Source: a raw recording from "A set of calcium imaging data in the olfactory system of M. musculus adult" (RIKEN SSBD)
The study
In vivo two-photon GCaMP imaging at several levels of the olfactory system (sensory neuron cell bodies, their axon terminals in glomeruli, mitral/tufted cells), comparing activity during nasal airflow and during odors at several dilutions.

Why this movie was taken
It is one trial of a concentration series with acetophenone, guaiacol and blank trials; here acetophenone 1:2700 (name and dilution inferred from the file label). The mouse is tracheotomized, with artificial sniffing at one cycle per 0.6 s (inferred). GCaMP3 reports calcium in olfactory bulb mitral/tufted cells, inferred to be dendrites in glomeruli. Both panels show the same 453 x 24 µm strip (0.66 µm per pixel). Top: gray fluorescence, fixed contrast, lightly smoothed. Bottom: dF/F against the mean of 48-53 s, blurred 4 µm: black no change, red +30%, yellow +80%, white +150% or more, blue -25%, cyan -50%. 214 frames, 0.103 s apart, each the mean of 3 scans, cover 48.0-69.9 s of a 73 s recording. Odor onset is not recorded; about 55 s is inferred from sampled trials of the series; the offset is unknown. There is no motion or bleaching correction, and the detector offset is not subtracted, so focus shifts or drift can also change dF/F.

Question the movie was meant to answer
Does calcium signal in this strip change around the odor period, where, when and in which direction, and does it follow the sniff cycle?

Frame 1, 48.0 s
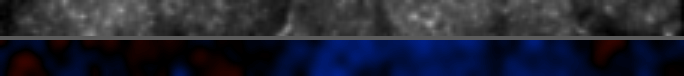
Mitral and tufted cells, the output neurons of the olfactory bulb, are at rest before odor, with no strong calcium rise anywhere in the strip. GCaMP3 fluorescence marks several finely mottled domains about 50-100 µm wide, separated by darker gaps. They are probably glomeruli filled with apical dendritic tufts, and the brighter curved process at one boundary may be a dendrite skirting a glomerulus.

In each glomerulus, axons of sensory neurons sharing one odorant receptor release glutamate onto these tufts, while periglomerular and short-axon cells inhibit both sides of the synapse. Depolarization lets calcium into the dendrites, so GCaMP3 reports excitation directly, but inhibition only as a fall from ongoing activity. Other work shows that airflow alone can drive sensory neurons, partly through their mechanosensitivity, so artificial sniffing may already impose a rhythm here. Acetophenone will test whether odor adds to that drive, suppresses it or alters its timing.

The central domains and those toward one end now sit modestly below their 48-53 s mean, whereas small patches near the opposite end sit slightly above. The low domains may be in the trough of a sniff-driven cycle, but noise or a small focus shift could do the same, and one frame cannot separate these.

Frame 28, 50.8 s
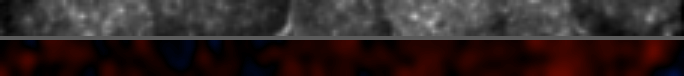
Before odor, calcium in the mitral and tufted dendrites already rises and falls with every artificial sniff, and neighbouring glomeruli do so on different schedules. In the brightest glomerulus, GCaMP3 signal peaks five times at 0.6 s spacing between 48.2 and 50.7 s, swinging from about +10-15% to about -10%. The large glomerulus at one end and the one beside the curved process rise with it. The small glomerulus beyond the brightest and the one at the adjacent end lag by about 0.1 s, and the dim one across the curved process by about 0.2 s. At 50.3 s, for example, the small glomerulus is high while the brightest has already fallen.

The lags change at domain borders, which favours glomerulus-specific activity over a shared focus shift. Each sniff probably drives each receptor's axons with its own delay, further shaped by local inhibition. Airflow alone is known to activate about half of glomeruli in sensory axons, to differing degrees (reviewed in PMC13116878). The trough seen in the first frame is therefore probably one phase of this cycle.

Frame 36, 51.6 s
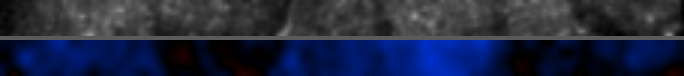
Still before the inferred odor onset, the mitral and tufted dendrites alternate between glomeruli within each sniff. The brightest glomerulus and its neighbour beside the curved process fall below the mean by 50.9-51.0 s, rise together at 51.2-51.3 s, then drop again, with the brightest near -15% at 51.6 s. The dim one across the curved process does nearly the reverse, raised at 50.9 and 51.5 s but low at 51.2-51.3 s. The small one on the other side of the brightest is also high at 50.9 s and low at 51.2 s.

These repeats continue the 0.6 s cycle of the preceding seconds, supporting airflow-driven input with a different delay or inhibition in each glomerulus. The pair's drop below its mean within about 0.2 s does not by itself demand movement: that mean is the middle of an ongoing rhythm rather than zero calcium, and GCaMP3 decays over about 0.2 s in beating heart cells (PMC4630588). Sideways movement at the sniff period is below about 0.1 µm. A small axial shift remains possible, but would not easily give neighbours such different phases.

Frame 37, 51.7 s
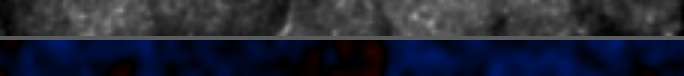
The mitral and tufted dendrites are still in their pre-odor sniff cycle, and this single 0.1 s step shows no distinct new event. The brightest central domain recovers from about -15% to about -6%, and its neighbour beside the curved process goes from about -8% to its mean. The dim domain across that process and the small domain on the brightest one's far side drift a few percent the other way.

This keeps the opposing pattern of the last second. The central pair last peaked at 51.2-51.3 s and was lowest at 51.5-51.6 s, so an upswing now suits the 0.6 s sniff, with sensory input beginning to depolarize those tufts again. The step is the usual size for the rising part of that cycle, and GCaMP3 can rise this quickly, so the recovery alone does not demand movement. One step cannot exclude a small focus shift.

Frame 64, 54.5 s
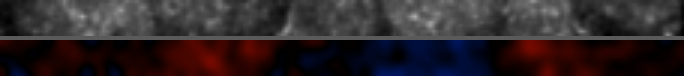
Mitral and tufted dendrites keep fluctuating with the 0.6 s sniff before the inferred odor onset. No domain exceeds about 15%, and none holds a steady rise. Arranged by sniff phase, the activity moves through the glomeruli in order. The large end domain and the central pair are high at 53.1 s; the opposite end and the small domain beyond the brightest follow about 0.1 s later. Those two are also high at 52.6 s, and the dim domain across the curved process peaks latest, about 0.2 s after the pair, at 52.1 and 54.5 s, with the brightest below its mean.

The central peaks at 51.2-51.3 s and the dim domain's peaks at 50.9 and 51.5 s fit the same order. Airflow therefore probably drives each glomerulus at its own delay, set by receptor input and local inhibition. A uniform focus shift would not easily produce these graded lags, although sniff-locked tissue movement remains possible.

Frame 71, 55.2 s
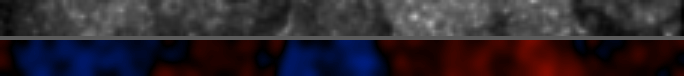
Mitral and tufted dendrites complete another sniff-timed sequence, and two glomeruli may then begin to depart from it as the inferred odor onset passes. The central pair is lowest at 54.6 s. By 54.8 s the pair and the large end domain rise together, the small domain and opposite end follow at 55.0 s, and the dim domain is still raised at 55.1 s, 0.6 s after its last peak. This repeats the order proposed earlier, strengthening the case for airflow locking.

At 55.2 s, the small glomerulus stays at about +10% when its airflow signal should be falling. The brightest is already about +6%, close to one sniff after its trough, while its neighbour beside the curved process is low as expected. Odor-driven receptor input, or the switch of the airstream itself, could be starting to excite these two glomeruli. The departures are no larger than the airflow swings, so they do not yet make an odor response.

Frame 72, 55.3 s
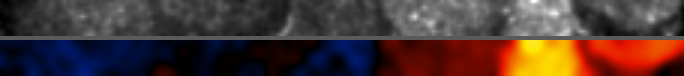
The small glomerulus beyond the brightest one now shows the first clear excitation of the trial. Its mitral and tufted dendrites jump from about +10% to about +70% within 0.1 s, and the glomerulus at the adjacent end rises to about +40%. Acetophenone has probably reached sensory neurons whose axons enter these two glomeruli, and the glutamate they release is driving a synchronous dendritic calcium influx.

Both glomeruli had peaked with airflow at 55.0 s, so this surge comes about half a sniff later and well exceeds any baseline fluctuation. It fills the small glomerulus and drops sharply at its border. The brightest reaches only about +12%, no more than an airflow peak, though earlier in the sniff than its usual one. A shared focus shift is therefore unlikely.

The domains toward the opposite end stay near or slightly below their mean, no lower than at the same phase before, so odor-evoked inhibition is not evident yet.

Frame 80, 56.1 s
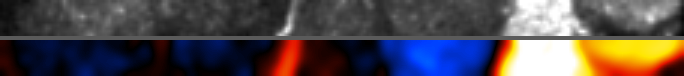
Acetophenone now drives neighbouring glomeruli in opposite directions. Mitral and tufted dendrites in the small glomerulus climb beyond the +150% display limit by 55.5-55.6 s and stay there, consistent with strong, sustained receptor input. In the end glomerulus, calcium peaks near +74% at 55.5 s, sags to about +55% and reaches about +80% by 56.0 s, so its excitation carries the sniff rhythm. The curved process follows similar timing, reaching about +40%, and is probably a dendrite of an excited cell.

The brightest glomerulus does the reverse. It slips below its mean by 55.6 s and deepens to about -20% at 56.0-56.1 s, when its airflow-driven peak was due. The fall halves in about 0.3 s, as if ongoing drive stopped and calcium cleared. Lost receptor input or inhibition from periglomerular and short-axon cells could do this.

Odor also weakens airflow responses elsewhere. The large far-end glomerulus misses its peak due at 55.5 s and sinks to about -10%, and the one beside the curved process rises only to its mean. The dim one still peaks on time at 55.6-55.7 s.

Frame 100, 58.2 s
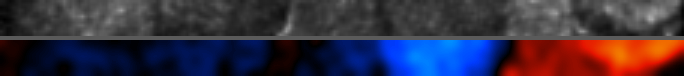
Acetophenone's excitation now splits: the small glomerulus loses its response while the end glomerulus keeps its own. In the small one, mitral and tufted dendrites leave the display ceiling after 56.6 s and step down sniff by sniff, dipping to about +90% at 57.0 s, rebounding to +110% at 57.2 s, pausing near +60% at 57.7-57.8 s and reaching +16% by 58.2 s. The end glomerulus peaks near +80% on every sniff, at 56.0, 56.6, 57.2 and 57.8 s, with troughs near +45%, leading its airflow peak time by about 0.14 s. Odor therefore still arrives with each sniff, and the small glomerulus is probably failing through receptor adaptation or presynaptic inhibition of its axons.

The brightest glomerulus deepens to about -30% and shows no sniff peaks at all, even as its strongly excited neighbour fades. Because its remaining fluorescence lies in the same tissue, this flatness argues against sniff-locked movement as a major source of the rhythms. The dim glomerulus also loses most of its rhythm and settles near -7%, and the other two keep a smaller one, so odor dampens airflow responses widely.

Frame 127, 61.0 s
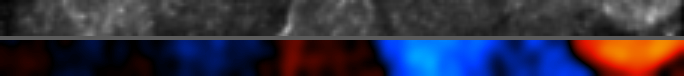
Acetophenone's excitation of the small glomerulus gives way to suppression: its mitral and tufted dendrites fall from about +16% to just below their mean by 58.7 s, then to about -15% from 59.5 s, with almost no sniff rhythm. Passive clearance of the odor-evoked calcium would end at baseline, so these tufts have probably lost their airflow drive too, through adapted or blocked sensory axons, or have come under delayed inhibition from periglomerular and short-axon cells.

The end glomerulus still receives input on every sniff. It peaks at 58.4, 59.1, 59.6, 60.3 and 60.9 s, waning from about +78% to +65%, with troughs between at about +35-40%. Odor offset therefore does not explain its neighbour's loss.

Beside the curved process, the airflow rhythm recovers, with peaks growing from about zero to +12% at 60.4 s. The large far-end glomerulus keeps a weak rhythm, and the dim one stays near -7% and almost flat. The formerly brightest glomerulus stays near -30%, unchanged as its neighbour goes from excited to suppressed, further weakening that neighbour as its sole source of inhibition.

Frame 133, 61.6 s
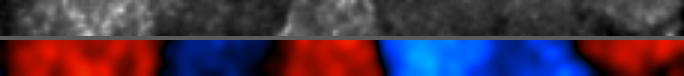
Several glomeruli change together within one sniff, as if acetophenone has just been switched off. Mitral and tufted dendrites in the large far-end glomerulus and the one beside the curved process dip slightly below their means at 61.2 s, then climb together to about +22% by 61.5-61.6 s, more than twice their pre-odor peaks. That is 14 sniffs after the 53.1 s peak they shared, so sensory axons are probably driving both at the usual phase. In the same sniff the odor-excited end glomerulus drops to about +18% at 61.3 s and rebounds only to about +33%, half its previous peak, while the curved process loses most of its raised signal. Odor removal explains both changes: the excited tufts lose their input, and those whose airflow responses odor had damped are released. Recovered sensory input or eased inhibition could raise the peak above its old size.

The dim glomerulus stays near -10%, which argues against a uniform focus shift. The once-brightest glomerulus, formerly in step with this pair, stays near -30%, so its loss of drive outlasts the probable odor period.

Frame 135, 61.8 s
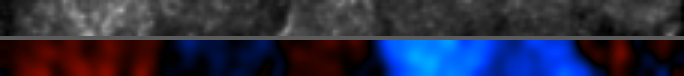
The airflow-driven excitation subsides within the same sniff: mitral and tufted dendrites in the large far-end glomerulus fall from about +23% at 61.6 s to about +9%, and those beside the curved process from about +22% to +4%, by 61.8 s. Sensory release probably stops between sniffs, and local inhibition may end one response sooner. The fall takes about two tenths of a second, roughly the decay GCaMP3 shows in beating heart cells (PMC4630588), so cleared calcium can account for most of it. These two glomeruli stay above their means at this point in the cycle.

The odor-excited end glomerulus falls with them, from about +25% to near baseline, below its +18% trough at 61.3 s. This fits vanishing odor drive. The once-brightest and small glomeruli stay near -32% and -20% throughout, so their suppression does not lift with the sniff, and the steadiness of their remaining signal argues against tissue movement as the cause of their neighbours' swing.

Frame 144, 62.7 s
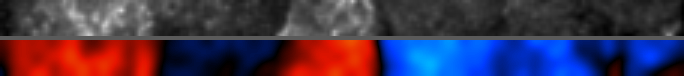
Airflow-driven excitation is now stronger in the far-end glomerulus and the one beside the curved process. Their mitral and tufted dendrites peak at 62.1 s, sink to about +7% and +3% at 62.4 s and climb to about +26% and +30% by 62.7 s. With the 61.5-61.6 s peak, this makes three successive highs 0.6 s apart, each two to three times the pre-odor peaks. Sensory input probably returns with every sniff, now amplified by weaker inhibition or recovered release. The slightly low dim glomerulus nears its mean at 62.2-62.4 s as the pair falls, so its rhythm is returning at its own later phase. The curved process dips about 8% at 62.4 s, as in its pre-odor troughs, so it gives no sign of extra movement.

The odor-excited end glomerulus instead slips below its mean from 61.9 s to about -17% and no longer peaks with the sniff. It seems to follow the small glomerulus from excitation into suppression, more slowly. The small and once-brightest glomeruli remain near -22% and -32%, so lost drive or lasting inhibition stays selective.

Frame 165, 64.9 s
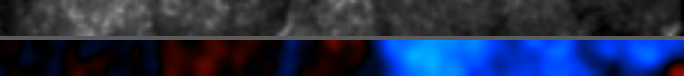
Airflow keeps driving the unsuppressed glomeruli sniff by sniff. Mitral and tufted dendrites in the far-end glomerulus and the one beside the curved process peak at about 62.7, 63.4, 64.0 and 64.5 s and sink toward their means at 63.0, 63.7, 64.3 and 64.9 s, one 0.6 s cycle throughout. The dim glomerulus does nearly the reverse, weakly raised at 64.1 and 64.7-64.9 s and low at 63.8 and 64.4 s, so its later phase has survived the odor response.

The three glomeruli that acetophenone excited or suppressed share none of this rhythm. The once-brightest stays near -33%, the small one near -24%, and the end glomerulus has now settled at about -24%, completing the slide into suppression. Their remaining fluorescence varies by under 1% with the sniff, so tissue movement can add little to the swings next door. Such flat, low signals, nearly 10 s after the inferred onset, suggest lost airflow drive, perhaps through adapted or presynaptically inhibited sensory axons. In other imaging, suppressed dendritic calcium was nearly always matched by reduced glutamate input (PMC8059884), which favours that reading, though lasting inhibition of the dendrites would look similar here.

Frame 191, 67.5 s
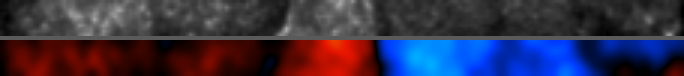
Airflow still drives the three unsuppressed glomeruli on the sniff cycle, and the dim one now joins the strengthening seen earlier in its neighbours. Its mitral and tufted dendrites reach about +13% on each sniff from 65.3 s and +19% at 67.2 s, against +5-8% before odor. The glomerulus beside the curved process peaks near +23% at 65.8 and 67.6 s, when the far-end one reaches only about +10%; both nearly reach their means at 66.6 s while the dim one is raised. This matches the earlier order, with the dim glomerulus lagging by roughly a third of a cycle. Reduced lateral inhibition or recovered release could explain the wider gain.

The once-brightest and small glomeruli hold near -32% and -23%, with a sharp edge against their active neighbour and no rhythm. The end glomerulus, flat at about -24% until 66.1 s, lifts to -18%, -17% and -14% on three successive sniffs at 66.3, 67.0 and 67.6 s. Its suppression is probably beginning to ease as sniff-timed input returns.

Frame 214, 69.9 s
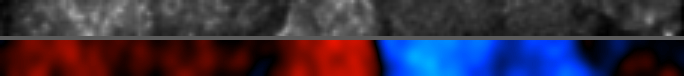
Airflow is driving the end glomerulus again, which makes it the first odor-affected glomerulus to recover. Its mitral and tufted dendrites rise on each sniff, to about -10% at 68.2 and 68.8 s and almost to their mean at 69.4 and 69.9 s, with troughs near -20% that become shallower. The last swings approach their pre-odor size of about 15%, and their phase is close to the pre-odor one, slightly behind the peaks beside the curved process. Sensory release is probably returning with the sniff as adaptation or presynaptic inhibition fades. Movement is an unlikely cause, because the small glomerulus next to it stays flat.

The once-brightest and small glomeruli remain near -32% and -22%, about 15 s after the inferred onset. Elsewhere the rhythm continues, with the dim glomerulus highest at 68.2-68.4, 68.9 and 69.5 s, after its neighbour's peaks. Acetophenone therefore left a glomerulus-specific aftermath: two losses lasting to the end of the movie, one recovery in progress and preserved airflow timing in the rest. The frames cannot separate lost receptor input from inhibition.

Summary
In the olfactory bulb, sensory axons excite mitral and tufted dendrites within each glomerulus, while local interneurons inhibit both. Before odor, all six glomeruli followed the 0.6 s sniff with weak calcium swings, probably driven by airflow, with delays spread over about 0.2 s. At 55.2-55.3 s, acetophenone probably began to excite two glomeruli. The small one exceeded +150% by 55.6 s; the end one reached about +80% and peaked on every sniff, about 0.14 s earlier in the cycle than before. The brightest glomerulus, between the small one and the active glomerulus beside the curved process, fell below its mean by 55.6 s, lost its rhythm and stayed near -30% to the end. The small one lost its excitation by 58.7 s and settled near -23%. During odor the other three were damped, the dim one almost completely. Near 61.2 s, probably odor offset, several changed within one sniff: the end glomerulus lost its excitation and slid to about -24%, while airflow peaks beside the curved process and at the far end grew beyond their old size. The dim one recovered over the next seconds, and the end one regained its rhythm from 66.3 s. Adaptation, presynaptic inhibition or dendritic inhibition could each explain the suppressed state; GCaMP3 in these dendrites cannot tell them apart.

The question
Yes for calcium and sniff following; attribution to acetophenone is strong but indirect. Calcium changes selectively and in both directions. At 48.0 and 54.5 s, swings stay within about 15%. At 58.2 s, the end glomerulus is strongly excited, the small one is fading and the brightest is suppressed. At 61.8 and 69.9 s, suppression spans the small and brightest glomeruli with a sharp border against their active neighbour. Sniff following is clear in all glomeruli before odor, strongest in the end one during odor, and absent in the suppressed states. In a blank trial all six rhythms persist to the end and no lasting flat suppression appears, although the brightest glomerulus rises briefly to nearly +50% at 55.5-56.2 s, so switching the airstream may excite it. The 1:300 acetophenone trial repeats the excited pair and the suppressed glomerulus. Single trials, unrecorded valve times and possible axial movement are the remaining limits, although suppressed tissue varies by under 1% with the sniff, so movement contributes little. The uncorrected detector offset makes percentages approximate.

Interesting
1. The brightest glomerulus loses baseline signal and rhythm for about 14 s, outlasting its neighbour's excitation and the probable odor period. Its resting brightness may therefore partly reflect airflow-driven activity that odor abolishes. I am confident of the loss, unsure of the cause. In other imaging, suppressed dendritic calcium was nearly always matched by suppressed glutamate input (PMC8059884), which favours lost input. Imaging sensory-axon calcium and dendrites together, with and without GABA-B blockade, would test this.

2. Both excited glomeruli overshoot into suppression, the more strongly excited one while odor is probably still present. At 1:300 the small glomerulus loses its excitation even sooner, and the end one also fades before the probable offset. Adaptation or blockade of sensory axons may scale with drive and also remove airflow responses. Confidence is moderate, with one trial per dose. Varying duration while imaging glutamate release, with recorded odor timing, would test it.

3. Odor damps airflow responses in glomeruli it does not excite, and they rebound above their old size after about 61.2 s. Lateral inhibition during odor, then its release, could do this; so could weak odor effects on their sensory neurons. Confidence is high for the change, which the blank trial lacks, and low for the mechanism. Imaging sensory axons with recorded valve times and shifted sniff rates would separate these.

